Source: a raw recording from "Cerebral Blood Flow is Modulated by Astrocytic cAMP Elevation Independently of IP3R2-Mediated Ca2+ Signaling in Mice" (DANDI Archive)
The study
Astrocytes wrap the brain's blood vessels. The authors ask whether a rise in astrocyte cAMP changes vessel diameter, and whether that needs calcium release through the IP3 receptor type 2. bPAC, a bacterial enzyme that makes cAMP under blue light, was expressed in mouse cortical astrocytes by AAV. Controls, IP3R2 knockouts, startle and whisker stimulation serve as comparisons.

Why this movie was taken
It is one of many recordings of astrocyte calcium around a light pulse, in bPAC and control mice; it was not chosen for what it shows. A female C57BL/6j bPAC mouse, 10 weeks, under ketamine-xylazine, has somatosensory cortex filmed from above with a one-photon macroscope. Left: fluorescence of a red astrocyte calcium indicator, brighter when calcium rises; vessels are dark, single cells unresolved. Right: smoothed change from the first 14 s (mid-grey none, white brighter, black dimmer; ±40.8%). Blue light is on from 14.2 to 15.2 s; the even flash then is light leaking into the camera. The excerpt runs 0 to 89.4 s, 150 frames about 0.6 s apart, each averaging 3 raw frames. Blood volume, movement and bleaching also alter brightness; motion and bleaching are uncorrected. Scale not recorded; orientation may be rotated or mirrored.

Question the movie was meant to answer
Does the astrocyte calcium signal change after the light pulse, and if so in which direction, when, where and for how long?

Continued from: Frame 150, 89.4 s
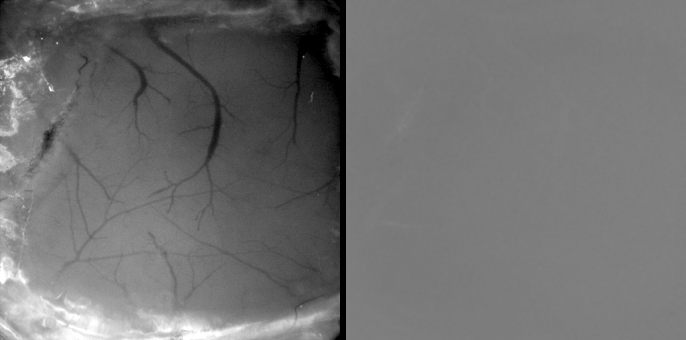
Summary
Cortical astrocytes normally hold cytosolic calcium low and release stored calcium when receptors on them are engaged. Here bPAC was meant to make cAMP inside them directly; cAMP itself was not measured.

From 0 to 13.8 s the population stayed at its resting signal. At 14.4 s leaked blue light lit the whole field, rim included. By 15.0 s the cortex was brightening although the leak should have been fading, and the rise continued after the light ended at 15.2 s, peaking near 16.2 s at about 42% above baseline in the left and lower central cortex and about 25% on the other side. It was broad, with no travelling front.

The signal then fell smoothly, halving by about 18.8 s, to a little under a fifth by 19.2 s and about 12% by 21.6 s, probably as pumps outpaced release. A shallow tail followed: about 6% at 34.8 s, 3 or 4% at 57.6 s, and 1 to 2% below baseline at 89.4 s. No second large rise appeared. Most pial vessels kept their width; two local exceptions are described below.

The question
Yes: the astrocyte indicator signal increases after the pulse, across the whole visible cortex. It is already rising at 15.0 s, peaks near 16.2 s, is halved by about 18.8 s and returns to the pre-light level between about 70 s in the upper cortex and 82 s in the lower left, with no convincing undershoot.

The movie answers direction, place and timing of the main response clearly. The neutral baseline through 13.8 s and continued growth at 15.6 and 16.2 s are the best evidence; the 14.4 s flash is not. A control mouse given the same pulse shows only the flash, with no rise from 15.6 s on, while the four other bPAC recordings compared also rise. Indicator photoactivation is therefore an unlikely cause. How long the tail lasts is less certain, because the control loses 5 to 6% by the end, so bleaching could hide a residue. Capillary blood volume could contribute. One control mouse cannot prove dependence on cAMP, and nothing here tests IP3R2.

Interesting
1. The decay has two phases, a fast one with a time constant near 3.4 s and then about a minute. Lingering cAMP could sustain slight calcium release; in neurons a bPAC-driven cAMP signal takes about 10 s to halve (PMC8522238). I am confident of the shape, not the cause or the tail's true length. A cAMP sensor and bleaching-matched controls would help.

2. The left and lower central cortex rises more than the other side, yet both decay with the same time constant and keep roughly the same ratio through the fast phase. Cells may clear calcium at similar rates from different peaks set by bPAC level, indicator or light. The gradient is clear; true regional physiology is a guess. Mapping expression and illumination, then imaging single cells, would test it.

3. Vessels changed only locally. A short stretch at the large vessel's bend widened by roughly a sixth or more, mostly before the light, then narrowed again, so it is probably spontaneous vasomotion. A fine vessel near the ragged one lost its dark blood line from about 20.4 s and never regained it; it may have constricted or emptied, and a link to the astrocytes is a guess. Two-photon diameter measurements with labelled plasma, repeated over many pulses, would test this.

